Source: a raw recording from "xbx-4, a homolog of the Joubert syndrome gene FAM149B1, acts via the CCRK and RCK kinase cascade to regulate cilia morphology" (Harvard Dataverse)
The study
The authors study XBX-4, the worm homolog of the Joubert syndrome protein FAM149B1, in sensory cilia. The deposit holds GFP time-lapses of amphid, phasmid and AWA cilia in wild type and dyf-18 mutants, with kymographs and particle velocities. DYF-18 is the worm's CCRK kinase.

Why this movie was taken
It is one of several recordings of the phasmid (tail) cilia in dyf-18 mutants, to set beside wild type. All recordings were deposited, including those filed as not moving or discarded; which group this one belongs to is not stated, so movement should not be assumed. Grey is GFP::XBX-4, from the xbx-4 promoter (promoter and tag order inferred from the file name); dendrites and autofluorescence may also appear. Live worm, one focal plane, one channel (488 nm), 218 frames 0.301 s apart (0 to 65.3 s), 0.133 µm per pixel, field about 68 µm wide. No stimulus is recorded; age, immobilisation and orientation are unknown. Light smoothing, fixed contrast with gamma 0.5 (brightest spots may clip), no bleach, drift or focus correction here. Brightness cannot be compared between movies.

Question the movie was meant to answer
In a dyf-18 mutant, where is GFP::XBX-4 in the phasmid cilia, and does any of the signal move along them over about a minute?

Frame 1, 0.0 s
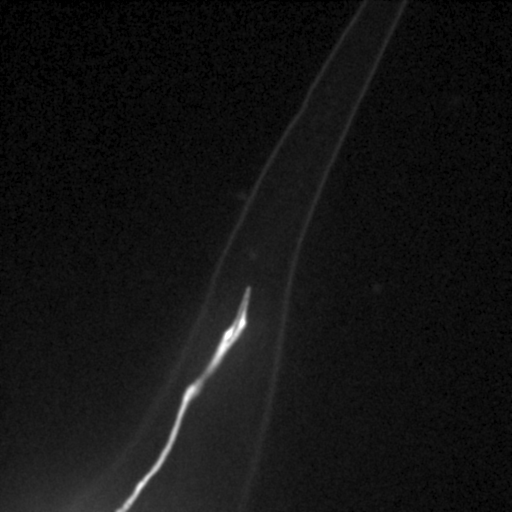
The phasmid is a paired sensory organ in the worm's tail. On each side, the neurons PHA and PHB send dendrites back from the lumbar ganglia, and each dendrite ends in a cilium that passes through a channel formed by sheath and socket glia to the outside, where it senses chemicals. In such cilia, kinesin-2 motors carry intraflagellar transport (IFT) trains along the axoneme to the tip and dynein returns them. In other work, DYF-18/CCRK and the related kinase DYF-5 limit cilium length and shape IFT, so this recording asks where XBX-4 sits, and whether it travels, without DYF-18.

Here GFP::XBX-4 fills the dendrite, which runs toward the narrowing tail, and is most concentrated in two staggered swellings where the bundle splits. These are probably the PHA and PHB ciliary bases. Beyond them, weaker signal converges into a tapering tip roughly 5–7 µm away, a plausible length for phasmid cilia, so XBX-4 appears to enter cilia in this mutant. The bulge about 9 µm nearer the cell bodies is more likely a dendritic varicosity or bend than a base, since a cilium starting there would be about 16 µm long.

One frame cannot separate stationary from moving protein, and without a wild-type match, base enrichment cannot be attributed to losing DYF-18.

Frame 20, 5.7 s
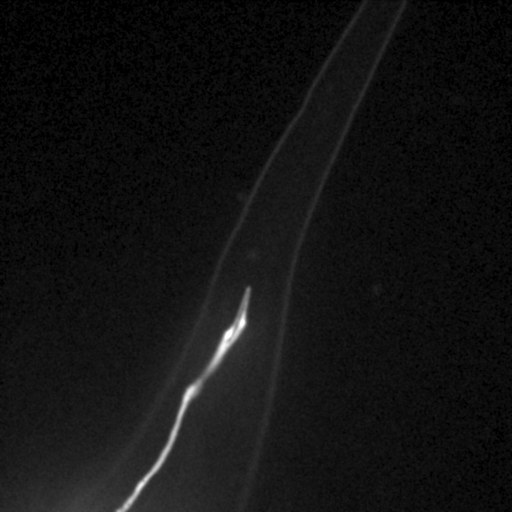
The phasmid endings hold their GFP::XBX-4 in a steady pattern over these 5.7 s. The two probable ciliary bases remain the richest sites, the weaker ciliary signal still reaches the same tip, and the dendritic bulge stays put, with no distinct particle that can be followed from base to tip or back. The endings also keep their position, so tissue movement is not hiding or mimicking transport here.

In wild-type worm cilia, IFT trains typically travel at about 0.5–1.3 µm/s, so one could cover much or all of a 5–7 µm cilium in this time. Not seeing one does not show that IFT has stopped: XBX-4 may ride trains too faintly to stand out from a diffuse or membrane-bound pool, and two overlapping cilia would blur them further. Likewise, the constant base signal could be anchored protein or a pool whose entry and exit balance, which brightness alone cannot distinguish.

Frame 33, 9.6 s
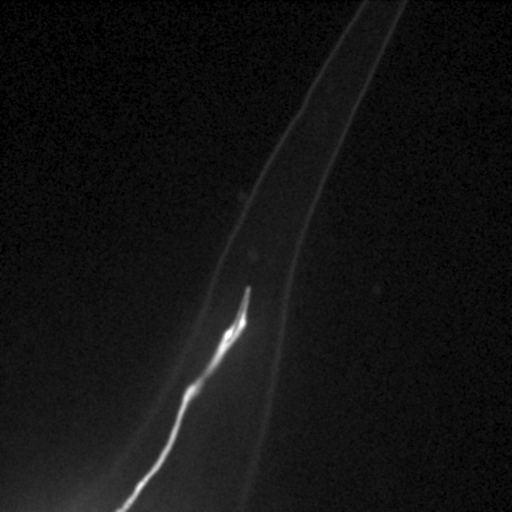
The phasmid endings keep the same overall GFP::XBX-4 pattern for another 3.9 s, with the two probable bases richest, but a small patch of XBX-4 now separates from the even ciliary signal. From about 8 s it stands roughly 9% above its surroundings, about 2 µm beyond the nearer base, where the two ciliary strands come together. By 9.6 s it has hardly moved, so it is not a train at typical wild-type speed, which would have covered about 1 µm or more since it appeared. It could be a slow or paused cargo group, or a local gathering of protein, and overlap of the strands hides which cilium holds it.

The tip is informative too: it stays narrow and dimmer than the bases, without a growing bulb. When trains reach the tip but cannot turn around or return, as in dynein-2 mutants, IFT proteins often pile up there. XBX-4 shows no such pile-up here. That does not establish normal IFT turnaround, because XBX-4 may not ride trains or may leave them before the tip.

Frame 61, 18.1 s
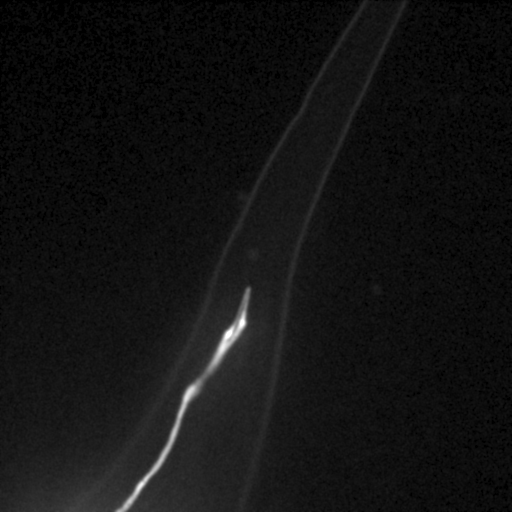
The phasmid cilia now carry a compact packet of GFP::XBX-4 toward the tip, slowly enough that it takes most of these 8.5 s to cover about 1.3 µm. It starts about 2 µm beyond the nearer probable base and moves tipward at about 0.15 µm/s, 10–15% brighter than the ciliary signal around it, reaching a point roughly 1.5 µm short of the tip by 18.1 s. The bases, dendritic bulge and tip outline stay put, so a shift of the tissue does not explain it.

This is directed movement of XBX-4, but several times slower than wild-type IFT; a known IFT cargo runs at about 0.7 and 1.2 µm/s in the middle and distal parts of phasmid cilia (PMC5145144). In other work, losing the related kinase DYF-5 uncouples the two kinesins and lets kinesin-II into the distal segment (PMC4171540), so a slow anterograde train is a reasonable guess. A motor-driven membrane patch or a slowly shifting cluster could look the same, and no motor is labelled.

Most XBX-4 does not move with it. The bright bases may partly reflect their larger volume, and anchoring or steady exchange with the dendrite both remain possible there.

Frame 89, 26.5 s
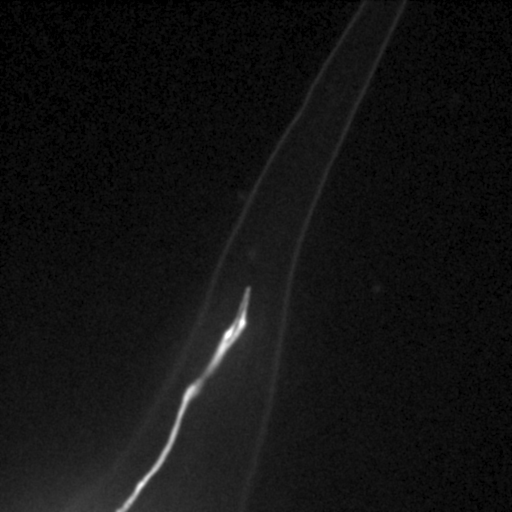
The XBX-4 packet in the phasmid cilia ends its run early in this interval. It is still visible about 1 µm short of the tip at 19–20 s, spreads, and by about 21 s can no longer be told from the ciliary signal. The tip does not gain a lasting bulb, so the protein probably disperses into the surrounding pool or becomes too faint or defocused to follow; a return trip is not seen. After that, the two probable bases remain richest, the weaker ciliary signal ends at the same tip, and the dendritic bulge stays fixed.

The packet adds only about a tenth to the local signal, so most ciliary XBX-4 belongs to a pool that shows no net movement. That pool may be anchored or at steady state. If some XBX-4 is soluble, with a diffusion coefficient of roughly 1–10 µm²/s as for many cytosolic proteins, it could spread through a 5–7 µm cilium in seconds to tens of seconds without riding IFT trains, leaving the same profile. Photobleaching and watching recovery would separate anchoring from exchange.

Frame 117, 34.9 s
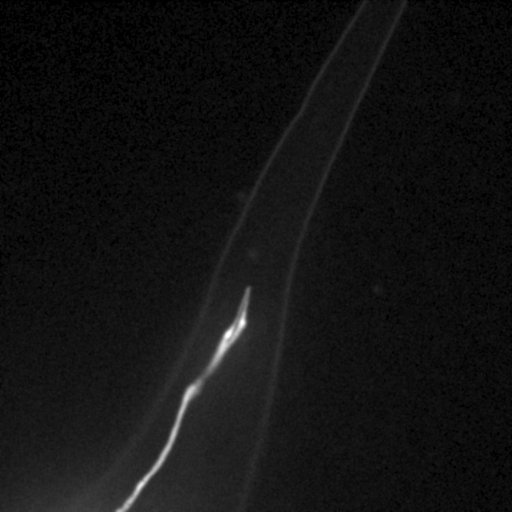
The phasmid endings hold GFP::XBX-4 in the same pattern for another 8.4 s. The two probable ciliary bases remain richest, the ciliary strands stay weaker, and no packet moves along them or along the dendrite. A bright train at about 1 µm/s would need 5–7 s to cross a cilium, and a slow packet like the earlier one would stay in view even longer, so the packets distinct enough to see are occasional. Any XBX-4 moving now is faint, diffuse or too closely spaced to resolve.

The cilia neither lengthen nor shorten visibly, but this says little about DYF-18's role in length control: in other systems, assembly and disassembly usually shift length over minutes to hours. The tip ends inside the tail outline, as expected for a phasmid opening on the side of the body. If a cilium tilts out of the focal plane there, its true end could lie farther on, so the earlier length estimate and lack of tip pile-up apply only to the visible portion.

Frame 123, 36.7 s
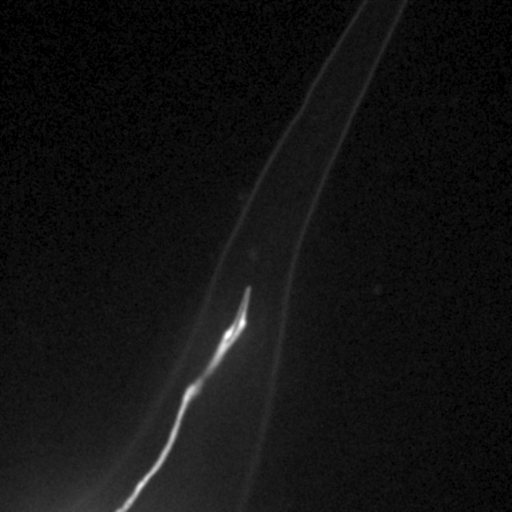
The phasmid cilia show no resolvable movement of GFP::XBX-4 over these 1.8 s. XBX-4 stays richest at the two probable bases and weaker along the converging strands to the same tip, while the dendritic bulge remains fixed. A train at typical wild-type IFT speeds would advance about 0.15–0.4 µm per frame, or 0.9–2.3 µm in total, so a bright one should be traceable as a progressive shift, yet none appears. The interval does not test slow transport: a packet moving like the earlier one, at about 0.15 µm/s, would shift only about 0.3 µm, less than its own apparent width.

Too few trains may enter in 1.8 s to judge how often they travel, and weakly labelled ones could still hide in the continuous ciliary signal. Most XBX-4 therefore probably sits in an anchored or diffusely exchanging pool, with fast trains, if they carry it, too faint to see here.

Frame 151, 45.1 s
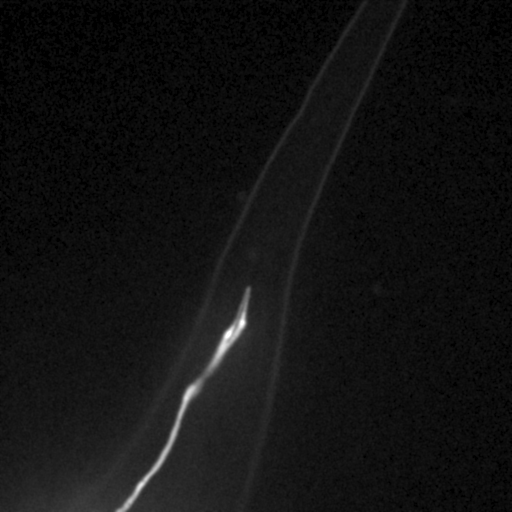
The phasmid cilia probably move a second packet of GFP::XBX-4 toward the tip during this interval. A faint enrichment, again about 2 µm beyond the nearer probable base, appears near 37 s and shifts tipward at about 0.2 µm/s, reaching about 1.2 µm short of the tip by 43–44 s before it fades. It is weaker and more broken than the first, so it is less certain, but it covers the same stretch in the same direction at a similar slow pace. The bases, tip and dendritic bulge keep their places. Repeated slow tipward runs would fit occasional anterograde transport of a small fraction of XBX-4, with the larger pool anchored or exchanging.

The persistent pattern also bears on where XBX-4 can reside. Many Joubert syndrome proteins are confined to the transition zone, a gate about 1 µm long at the ciliary base. Here XBX-4 also extends through the cilia and fills the dendrite, so in this mutant it is not restricted to that gate, although a transition-zone fraction could lie within the bright bases. If the transgene is overexpressed, some dendritic and ciliary signal may be surplus protein.

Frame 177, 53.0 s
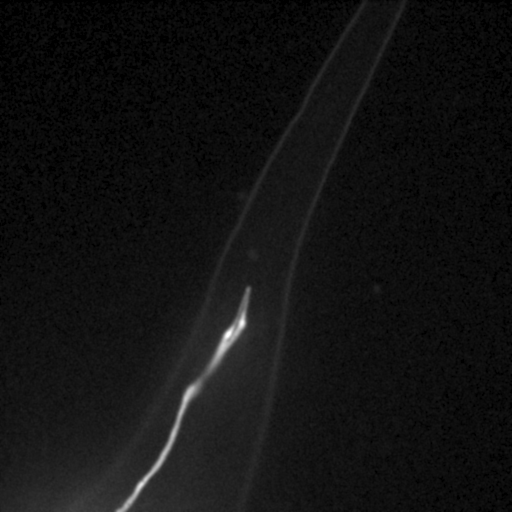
The phasmid neurons keep GFP::XBX-4 in the same pattern for another 7.9 s: richest at the two probable ciliary bases and weaker along the strands to an unchanged tip. No further packet can be followed. The bases and the dendritic bulge dim by about 12–16%, while the dendrite between the bulge and the cell bodies and the ciliary tip change much less. A loss confined to the middle of the ending is more likely a small change in its depth than protein leaving, since XBX-4 gains on neither side of it.

The steady tip also matters for how DYF-18 may act. In other work, loss of the related kinase DYF-5 disturbs the coordination of the two worm IFT kinesins, so that the IFT complex travels with kinesin-II, which then enters the distal segment (PMC4171540). If DYF-18 loss does the same in these cilia, XBX-4 could be carried outward with kinesin-II without building up at the tip, provided it is released or recycled promptly. With no motor labelled, a co-expressed kinesin-II or IFT marker would be needed to test this.

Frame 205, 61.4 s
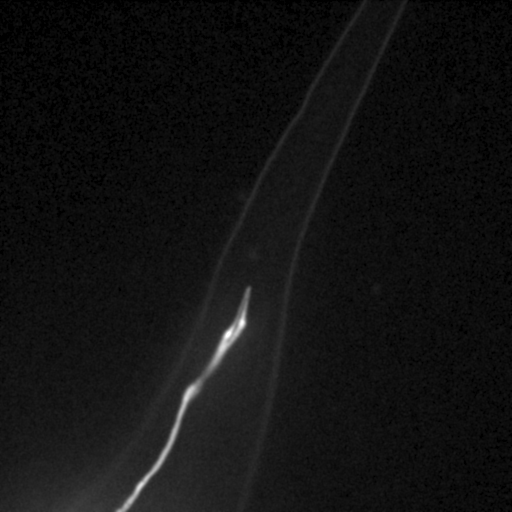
The phasmid neurons keep GFP::XBX-4 where it was for another 8.4 s: richest at the two probable ciliary bases, weaker along the cilia to the same narrow tip, and continuous through the dendrite and its fixed bulge. No packet can be followed in either direction. The base signal is no lower at the end of the interval than at its start, although it is about a fifth below its level at the beginning of the recording. The dendrite has lost a similar share, so bleaching with small focus changes explains the loss better than XBX-4 draining from the bases.

Over about a minute, then, this dyf-18 mutant admits XBX-4 to its cilia, maintains a stable overall distribution, and only occasionally shows a slow packet heading tipward. Local anchoring, balanced exchange and faint fast IFT all remain compatible with the larger pool. Whether losing DYF-18 altered XBX-4's movement still depends on matched wild-type recordings and kymographs.

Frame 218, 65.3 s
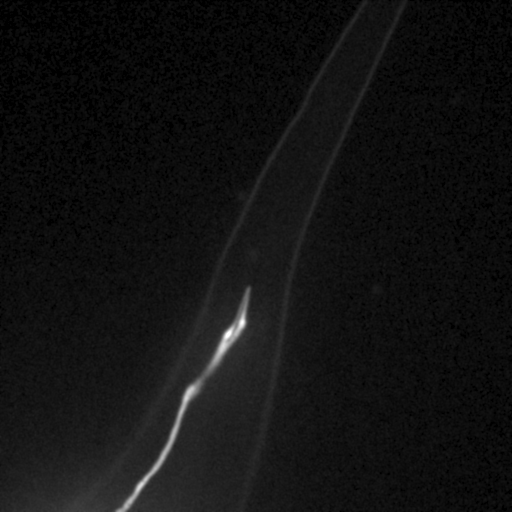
The phasmid neurons end the recording with GFP::XBX-4 arranged as before. It is richest at the two probable ciliary bases, weaker along the converging cilia to the same narrow tip, and continuous through the dendrite and its fixed bulge. Over these last 3.9 s a typical wild-type IFT train would cover about 2–5 µm, yet no packet advances in either direction.

For this dyf-18 mutant, the answer is clear on location and partly positive on movement: XBX-4 occupies dendrite, base and cilium, and most of it shows no net movement, but one slow tipward packet at about 0.15 µm/s, and probably a second, crossed the outer half of the cilia earlier. No return movement was resolved. The brightest sites may include the periciliary membrane compartment, the swollen dendrite ending just below the transition zone, where ciliary proteins are often held before entry. Shape alone cannot separate that compartment from the transition zone, so XBX-4 could be concentrated in either. A stable pattern does not mean immobile molecules, and DYF-18's effect cannot be judged without wild type.

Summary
PHA and PHB send dendrites back to a shared glial channel in the tail, where each ends in a chemosensory cilium built and maintained by intraflagellar transport (IFT). In this dyf-18 mutant, GFP::XBX-4 fills the dendrites, is richest at two staggered swellings that are probably the ciliary bases, and extends more weakly to a tip about 5–7 µm beyond them. That overall pattern lasts the whole 65.3 s: the tip forms no bulb and the dendritic bulge stays fixed. Within it, a compact XBX-4 packet 10–15% above the local signal moves tipward from about 8 to 19 s, covering 1.6 µm at about 0.15 µm/s and fading roughly 1 µm short of the tip. A fainter, probable second packet takes the same stretch from about 37 to 44 s at about 0.2 µm/s. Both are several times slower than wild-type IFT. The larger pool shows no net movement and may be anchored, exchanging at steady state, or carried partly on trains too faint to resolve. Signal falls by roughly a fifth overall, as bleaching and small focus changes would produce. A swollen base also holds more protein simply by volume, so its brightness alone does not prove tethering.

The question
Location is fairly clear: every frame from 0.0 to 65.3 s shows XBX-4 in the dendrite, most concentrated at the probable ciliary bases and weaker along the cilia to the tip. The base assignment rests on shape, without a transition-zone marker. Some of the signal does move: a kymograph along the cilia shows one clear slow tipward packet and one weaker one, both in the outer half where the two strands overlap. No return movement or dendritic transport is resolved. Tipward trains at 0.5–1 µm/s and about 15% above the local signal should have stood out in the outer cilium and did not; trains near 5% would be missed. A second dyf-18 recording of this set shows similar slow tipward tracks, though that worm drifts; two wild-type recordings gave no equally clear track. That is too few to say that losing DYF-18 causes the slow movement.

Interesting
1. The packets move at about 0.15–0.2 µm/s, whereas a known IFT cargo travels phasmid cilia at about 0.7–1.2 µm/s in wild type (PMC5145144). Loss of the related kinase DYF-5 lets kinesin-II run into the distal segment (PMC4171540), so slowed or uncoupled motors are a possible cause. I am confident of the first packet, less so of the second, and unsure of the motor. Two-colour imaging of XBX-4 with kinesin-II, OSM-3 or an IFT protein, in mutant and wild type, would test it.

2. The two probable bases are staggered by about 2.4 µm, yet their strands converge on one visible tip. The cilia may differ in length, or one may end earlier, hidden by overlap. I am fairly sure of the stagger but unsure of its cause. Labelling PHA and PHB separately, with a transition-zone marker, would test both and show which cilium carries the packets.

3. The dendrite carries a fixed bulge about 9 µm before the first base. It could be a varicosity, a bend, or a place where the two dendrites separate or meet their glia. I am confident that it persists, but not of its identity. A membrane marker with labelled sheath and socket glia, or electron microscopy, could distinguish these.

